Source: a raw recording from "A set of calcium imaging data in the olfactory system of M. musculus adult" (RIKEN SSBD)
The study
The authors use in vivo two-photon imaging of GCaMP in adult mice, from sensory neurons to olfactory bulb mitral/tufted cells, and compare activity during nasal airflow and during odors at several dilutions.

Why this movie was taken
It is one trial of many in that comparison, not chosen for what it shows. The mouse is tracheotomized, with artificial sniffing, one cycle per 0.6 s (inferred). GCaMP3 (brighter when calcium rises) is in mitral/tufted cells, probably dendrites in glomeruli (inferred). Odor: octylamine 1:100, read from the label 'Oct100', for 12 s; onset about 55 s is inferred, not recorded. Both panels show the same 429 x 24 µm strip. Top: fluorescence, lightly smoothed. Bottom: dF/F against the mean of 48-53 s, 4 µm blur; black no change, red +30%, yellow +80%, white +150% or more, blue -25%, cyan -50%. 264 frames, 0.106 s apart, each the mean of 3 scans, cover 48.0-75.8 s of 81 s. Detector offset is not subtracted and motion and bleaching are not corrected, so drift can mimic change. No glomerulus is labelled.

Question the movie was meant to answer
Does calcium in this strip change around the odor exposure, where and when, and does it follow the sniff cycle?

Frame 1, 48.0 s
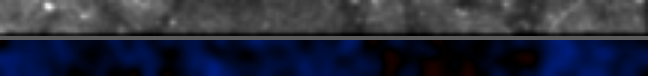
The mitral and tufted cells, the olfactory bulb's output neurons, are at rest here before the inferred odor onset. Each typically sends one apical dendrite into a single glomerulus, where it receives glutamate from the axons of sensory neurons that share one odorant receptor. Depolarization opens calcium channels and NMDA receptors, so GCaMP3 brightens with synaptic drive and spiking, while periglomerular and granule cells hold that drive back by inhibition. Sensory neurons also respond to airflow itself, so artificial sniffing can pace the bulb without odor. Octylamine, an amine, should add drive only in glomeruli whose receptors bind it, and may suppress neighbours.

The resting GCaMP3 signal is a diffuse, mottled haze, probably interwoven dendritic tufts, with a few bright puncta and darker gaps that may be vessels or borders between glomeruli. Calcium signal lies modestly below its 48–53 s mean along much of the strip and at or slightly above it in a few small patches, with no strongly active region. The broad dip could be a low point between sniffs, but drift or a slight focus shift would look the same; several 0.6 s cycles, about six frames each, are needed to tell.

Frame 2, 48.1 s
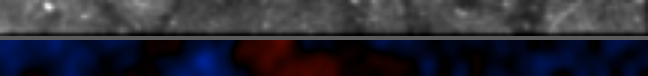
Calcium probably begins to rise in one group of mitral/tufted dendrites while most of the strip stays near rest. Within a single 0.1 s frame, a continuous patch just left of the middle goes from at or slightly below its mean to modestly above it, by less than 30%. The patch is about 65 µm long, within the usual size range of a mouse glomerulus, so it could be one glomerulus's tuft driven together by sensory axons sharing a receptor. With odor onset inferred to be about 7 s away, airflow on a sniff would be the likelier drive.

Tissue beside the patch dips a little further, while the dip toward the far right end eases. Inhibition of neighbours could produce such a pair, but so could tissue movement, although the even resting texture under the patch makes a purely sideways shift less convincing. One frame is not yet an event; recurrence about every six frames would support sniff locking.

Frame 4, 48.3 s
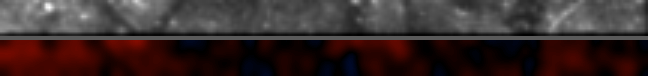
Calcium signal rises slightly across most of the strip within about 0.2 s, as a shared airflow-driven input to many mitral/tufted tufts might produce. The left end goes from about 6% below its mean to 10% above it, and the wedge in the left third, the tissue just right of the middle and the far right gain roughly 6–8%. Puncta and dark borders hold their place, so sideways movement is unlikely, but a small depth shift could still contribute.

The patch that led at 48.1 s stayed raised for one more frame and has now fallen back close to its mean while the left end is still climbing, so the two are out of step. That fall is not too quick for GCaMP3, which in purified form releases calcium with a half-time near 0.13 s at 37 °C [PMC4630588]. One glomerulus's tuft driven earlier in the sniff than its neighbours therefore stays plausible. Only about half a cycle has passed, and odor is not yet expected.

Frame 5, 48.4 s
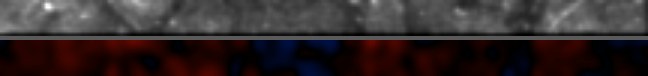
The mitral/tufted dendrites begin to come down from the small 48.3 s rise, and they do so out of step. The patch just left of the middle, which rose first, has already dropped to about 2% below its mean. The left end falls from 10% to 5% above its mean but is still raised, as are the wedge, the tissue beside it and the tissue just right of the middle, all by about 4–5%. The far right is nearly back to baseline.

Each step is only a few percent, close to the flicker between neighbouring frames, so no single patch proves a calcium event. Still, a group that rises first and falls first fits neighbouring glomeruli following the same airflow at different moments of the sniff, and is harder to explain by one movement shared by the whole strip. Recurrence in the next cycles is needed before any of this is called a response. These swings set the resting level that a sniff-locked or octylamine response must exceed.

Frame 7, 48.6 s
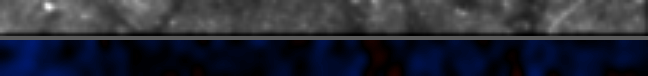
Calcium signal falls from modestly raised to slightly below its mean across most of the strip, closing what looks like one airflow cycle in the mitral/tufted cells. The left end goes from about 5% above its mean to 5% below it over two frames. The patch just left of the middle reaches its low point at 48.5 s and is already recovering at 48.6 s, so it again runs about 0.1 s ahead. No wave of inhibition is needed, because GCaMP3 signal would fall as soon as the airflow input pauses.

Puncta and the oblique process near the right end stay in place, which argues against sideways movement, though a small depth shift could still add to a fall shared so widely. The strip is now low again about 0.6 s after the 48.0 s dip, matching one sniff. Breathing or pulse could also produce this, and one repeat cannot establish a rhythm.

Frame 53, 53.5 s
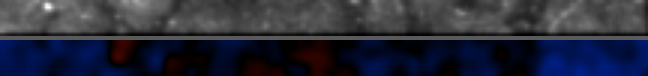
The mitral and tufted dendrites are still near rest, but they follow a steady 0.60 s rhythm, the artificial sniff, in the eight cycles since 48.6 s. Regional calcium swings stay within about 10% of the mean. The order repeats: the patch just left of the middle, about 65 µm long and sharp-edged, leads the left end by about 0.12 s, and the far right leads it by about 0.05 s. Fixed lags suit airflow-driven input reaching glomeruli at different sniff phases. In other work, airflow alone drives about half of glomeruli in sensory axons, and the dendrites of airflow-responsive mitral cells reach about 80% [PMC13116878]. Sideways movement locked to the sniff is below 0.1 µm; depth movement remains possible, but one shared movement would not readily give this staggered order.

One event stands out. At 51.8–51.9 s the wedge in the left third brightens by about 13%, nearly 30% at its core, and fades by 52.2 s while its surroundings follow the usual rhythm. So these dendrites can flare without odor. An octylamine response must outlast or exceed both.

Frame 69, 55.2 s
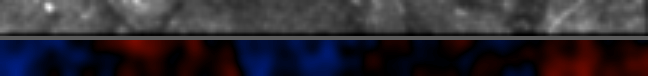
Calcium probably rises in a local group of mitral/tufted dendrites in the left third, close to the inferred odor onset but no more than it did without odor. They sit in a bright wedge, about 40 µm wide where the strip cuts it, between darker borders that may be the edges of one glomerulus. Signal there starts about 5% below its mean at 54.3–54.7 s, climbs to about 12% above it by 55.0 s, more at its core, and is still at 5% at 55.2 s after the left end has sunk. A rise over about 0.2–0.3 s with a similar fade suits calcium in a tuft.

This flare has the same place, size and duration as the one at 51.9 s, well before odor, so a spontaneous or airflow-driven burst is the simpler reading, and early octylamine drive is not needed. The resting order still runs beneath it: the patch just left of the middle leads at 54.8 s, then drops below its mean. The far right is about 6% above its mean at 55.2 s, within its resting range. Growth or persistence over the next sniffs would be needed to favor odor.

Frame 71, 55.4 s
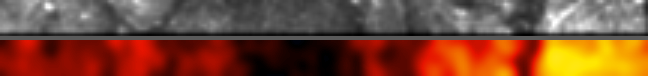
Mitral and tufted dendrites at the far right now show a strong calcium rise, the first to clearly exceed the resting rhythm. Signal across about 70 µm climbs from a resting level at 55.2 s to roughly 45% above its mean at 55.3 s and 70% at 55.4 s, nearly 90% at its brightest spots. The oblique process and surrounding haze brighten without visibly moving, so a focus shift alone is an unlikely explanation. A second territory, about 65 µm wide, rises less, to roughly 40%. A dark gap between them rises least, so they may be two glomeruli with different input.

The timing fits octylamine reaching sensory neurons, whose glutamate release would depolarize these dendrites, although one stronger airflow response is still possible. The left third joins about 0.1 s later: the left end reaches 18%, the wedge 22% and the tissue beside it 16%, already above their resting peaks of about 5–13%. That makes a weaker, wider recruitment likely. The patch just left of the middle only reaches its usual resting peak, so the drive is uneven.

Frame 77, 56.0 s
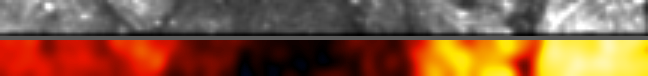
Mitral and tufted dendrites at the far right keep their calcium high and add to it, as expected if each sniff brings another pulse of octylamine-driven glutamate before GCaMP3 has decayed. Their signal climbs from about 70% to 87% above the mean by 55.5 s, levels off until 55.7 s, then steps up to about 110% at 55.9–56.0 s. This second rise starts about 0.55 s after the first, close to one sniff. The neighbouring territory reaches about 60%, eases to 50% and rises again to 67%, so its drive is probably weaker. Persistence through a full cycle makes a single strong airflow response unlikely.

The left end peaks at 29% at 55.5 s, falls to 8% by 55.8 s and rebounds to 27%. Its rhythm looks like the resting one but rides about 15–20% higher, trough included, so an odor-driven rise probably lies beneath it. The wedge follows the same course slightly higher, from 33% through 18% to 32%. The middle stays within a few percent of its mean, too little to show inhibition.

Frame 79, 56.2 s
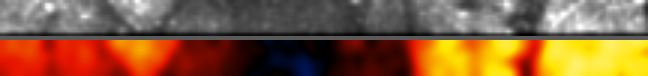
Mitral and tufted dendrites in the left-third wedge now respond more clearly, building on the calcium left from the previous sniff. Signal there climbs from about 32% above the mean at 56.0 s to 43% at 56.1–56.2 s, with a core above 60%, and holds as the left end, which peaks at 36% at 56.1 s, begins to ease. The rise follows the wedge's dark borders, which hardly move, so a separate glomerulus with its own octylamine drive is a good reading. Its level is far above the brief flares it showed before odor.

The far right has passed its peak of about 110% and slips to 91%, while its neighbour reaches 76% and eases slightly. These small losses suit GCaMP3 decay between pulses of sensory input. The gap between them stays near 35%, so the two territories remain distinct.

The middle stays at its mean overall, with only small spots about 8% below it, and its usual airflow peak of about 5% is largely missing. Suppression of that drive is possible, but it is unproven unless it lasts.

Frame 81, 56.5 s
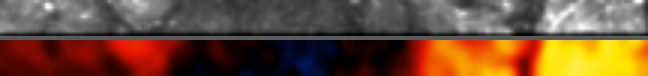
Mitral and tufted dendrites at the far right are between sniff-driven pulses of input, and their calcium is probably starting to rise again. Their signal eases from 91% above the mean to 74% at 56.4 s, then recovers to 81% by 56.5 s. This upturn comes about 0.6 s after the previous one, fitting sniff-paced octylamine input on a calcium level that never clears. The neighbouring territory falls to roughly 52% without a clear upturn, so its drive runs slightly later in the sniff.

The left end drops from 32% to 13% within 0.2 s, and the wedge loses about half its signal just as quickly. These falls are near the limit of what GCaMP3 can follow, since the purified indicator releases calcium with a half-time near 0.13 s at 37 °C [PMC4630588]; they fit input that stops between sniffs, though a little movement may add to them. The wedge still stands at 22%, above its surroundings, consistent with a weaker response.

The middle dips to about 5% below its mean at 56.4 s and recovers to 2% below it. This is no deeper than its resting trough, so it does not show inhibition.

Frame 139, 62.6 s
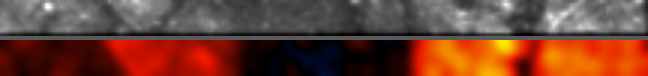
Mitral and tufted dendrites at the far right now respond much less, although the inferred octylamine exposure continues. Their sniff peaks decline from about 100% above the mean at 56.7 s to 44% now, with troughs near 20%. The neighbouring territory declines less, from peaks near 74% to 57%, and is now the stronger, which argues against uniform bleaching. In other work, bulb output falls during repeated odor while sensory input stays fairly stable [PMC8474650], so part of this could arise in the bulb; receptor adaptation or GABA feedback onto sensory terminals could also differ between glomeruli.

The wedge gave strong sniff-paced peaks of 42–47% between 57.3 and 59.2 s and has since faded to about 25%. A group about 40 µm wide on its middle side built up more slowly, from 5–18% near 57 s to 25–28% at 59–61 s, and now holds about 22% with little sniff rhythm. Slow recruitment is plausible.

The middle still follows the sniff, but its peaks no longer pass its mean by more than about 1%, against 4–8% at rest. Octylamine seems to blunt its airflow drive. In other work such suppression mostly reflects weaker glutamate input rather than inhibition of the dendrites themselves [PMC8059884].

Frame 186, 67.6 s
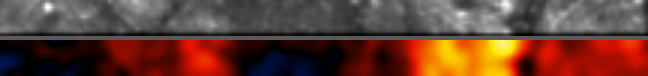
Two groups of mitral and tufted dendrites change course together near 67 s, when the octylamine exposure was due to end. At the far right, calcium has kept sinking through the exposure to sniff peaks near 40%, and in the last cycle drops to 12–25%, so its odor drive is probably ending as well as adapted. The group on the middle side of the wedge does the opposite. It had sunk to about 5–10% in its troughs, with sniff peaks falling about 0.25 s ahead of those elsewhere, near the others' troughs, as if each odor pulse suppressed it. From 67.1 to 67.3 s it jumps from 7% to about 25%, more at its core, while most of the strip is low, and it holds that level through the next pulse. An OFF response, perhaps release from odor-driven inhibition, fits best; neurons around glomeruli are known to respond to odor offset [PMC3578271].

The neighbouring territory keeps its sniff rhythm, about 43% in its trough and 64% at its peak, with brighter spots, so its input shows no sign of ending yet. The wedge has fallen to 3–15%. The middle's airflow peaks are still flattened, a weak suppression that has now lasted through most of the exposure.

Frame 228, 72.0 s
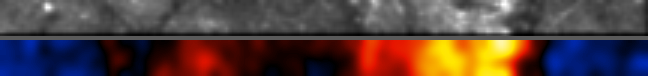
Mitral and tufted dendrites reorganize as octylamine drive ends. At the far right only a weak pulse of about 8% remains near 67.9 s, and calcium then sits about 5–13% below its mean from about 68.3 s. The left end undershoots too, so lost airflow drive, after-inhibition or bleaching could each contribute.

The group on the middle side of the wedge gives a clear OFF response. It peaks near 34%, with a core of 50–60%, at 67.9–68.5 s, then fades to about 15% by 72.0 s. Release from odor-driven inhibition, or rebound, would explain it.

The neighbouring territory dips to 36% at 68.5 s, lingers near 43%, then climbs from about 69.7 s to 72% at 72.0 s. Its sniff swing shrinks from about 11% to 2%, although it is as bright as before. Octylamine lingering in the mucus should still be paced by inhalation, so tonic input or a sustained bulb circuit is likelier; tonic glutamate signals without breathing rhythm occur in awake mice [PMC8059884].

A group about 35 µm wide on the neighbour's middle side rises slowly from about 69–70 s to about 30%, brightest along a dark border. The middle regains full sniff swings and rides about 5% above its mean, so the weak suppression there ended with the odor.

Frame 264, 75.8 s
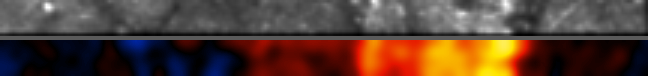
Mitral and tufted dendrites in the neighbouring territory remain driven about 9 s after the inferred odor end, while most of the strip has returned to its resting rhythm. Their calcium reached about 75% near 73.2 s and now wanders between 54% and 66%, with almost no sniff rhythm. Input locked to inhalation is therefore not what sustains it. Tonic sensory input or reverberating circuit activity is likelier than slow GCaMP3 decay. The lost rhythm at equal brightness also shows that movement of bright tissue did not make its earlier sniff pulses.

The group on its middle side rose to about 45% by 72.3 s and has held 30–40% since, with brighter parts near its border, which favours late recruitment over a brief shift. The group beside the wedge has faded from about 15% to its mean, ending its OFF response.

The far right again swings around baseline, so bleaching alone cannot explain its 72.0 s undershoot. The middle leads and the left end follows by about 0.1 s, as before odor, so this rhythm needs no octylamine. The middle's peaks, up to 14%, now exceed those before odor, perhaps a mild rebound of its airflow drive. Depth movement paced by the sniff could still add a little to these resting swings.

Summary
Mitral and tufted cells receive glutamate in glomeruli from sensory axons sharing one receptor, while local interneurons restrain them. GCaMP3 reports the resulting calcium.

From 48.0 to 55.2 s the strip followed a 0.60 s rhythm, mostly within 10% of its mean, with the patch just left of the middle leading the left end by about 0.12 s. The wedge also flared briefly at 51.9 and 55.0 s, so that alone is not odor. At 55.3–55.4 s, near the inferred octylamine onset, the far right rose to about 70% above its mean, the neighbouring territory to 40% and the left third to about 20%. The far right reached 110% near 55.9 s, fell to 20–45% by 62.6 s, lost its drive soon after 67 s and then dipped about 10% below its mean.

Three other patterns appeared. The middle's airflow peaks were flattened during odor and recovered afterwards. The group on the middle side of the wedge built up slowly, sank, then jumped at 67.1–67.3 s and peaked near 68–68.5 s, an OFF response gone by 75 s. The neighbour dipped at 68.5 s, then climbed from about 69.7 s to 70–75% with little sniff rhythm, while a group on its middle side joined from about 70 s. Three repeat octylamine trials of this strip show the same sequence in the same places.

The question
Yes, calcium changes around the odor exposure, differently in each territory: excitation that adapts (far right), excitation that persists (neighbour), weak suppression (middle), an OFF response (beside the wedge) and late recruitment (beside the neighbour). Agreement across four trials makes random drift a poor explanation. The trials are all octylamine, with no blank, so timing rather than a control ties this to the odor.

It also follows the sniff. During odor the far right and neighbour swing by about 11–13% either way at 0.60 s, and sniff-locked sideways movement stays below 0.1 µm. After odor the neighbour is equally bright but its swing falls to about 2%, so movement did not make those pulses. The falls are also within GCaMP3's reach, with a half-time near 0.13 s for the purified indicator at 37 °C [PMC4630588]. The small resting rhythm is less secure, since depth movement was not measured, but its fixed lags favour airflow-driven calcium.

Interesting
1. The neighbour outlasts the odor and exchanges sniff-paced for tonic calcium. Lingering odor should still be paced by inhalation; tonic sensory input or a self-sustaining circuit fits better. Confidence is high in the change and low in the cause. Image sensory axons and glutamate in the same glomerulus while measuring odor concentration.

2. The group beside the wedge peaks out of step with the others late in the odor, then fires at its end. This suggests odor-driven inhibition followed by release, although weaker sensory input during odor could do the same [PMC8059884]. Confidence is high in the OFF response and moderate in release. Vary odor duration and block GABA-A receptors; the response should move with the odor's end and shrink under the block.

3. The far right responds most strongly but adapts most, while its neighbour stays high. Bulb output can adapt while sensory input stays stable [PMC8474650], but receptors or presynaptic GABA feedback may also differ. Confidence is high in the contrast and low in the cause. Compare axon and dendrite calcium across dilutions, with GABA-B receptors blocked.

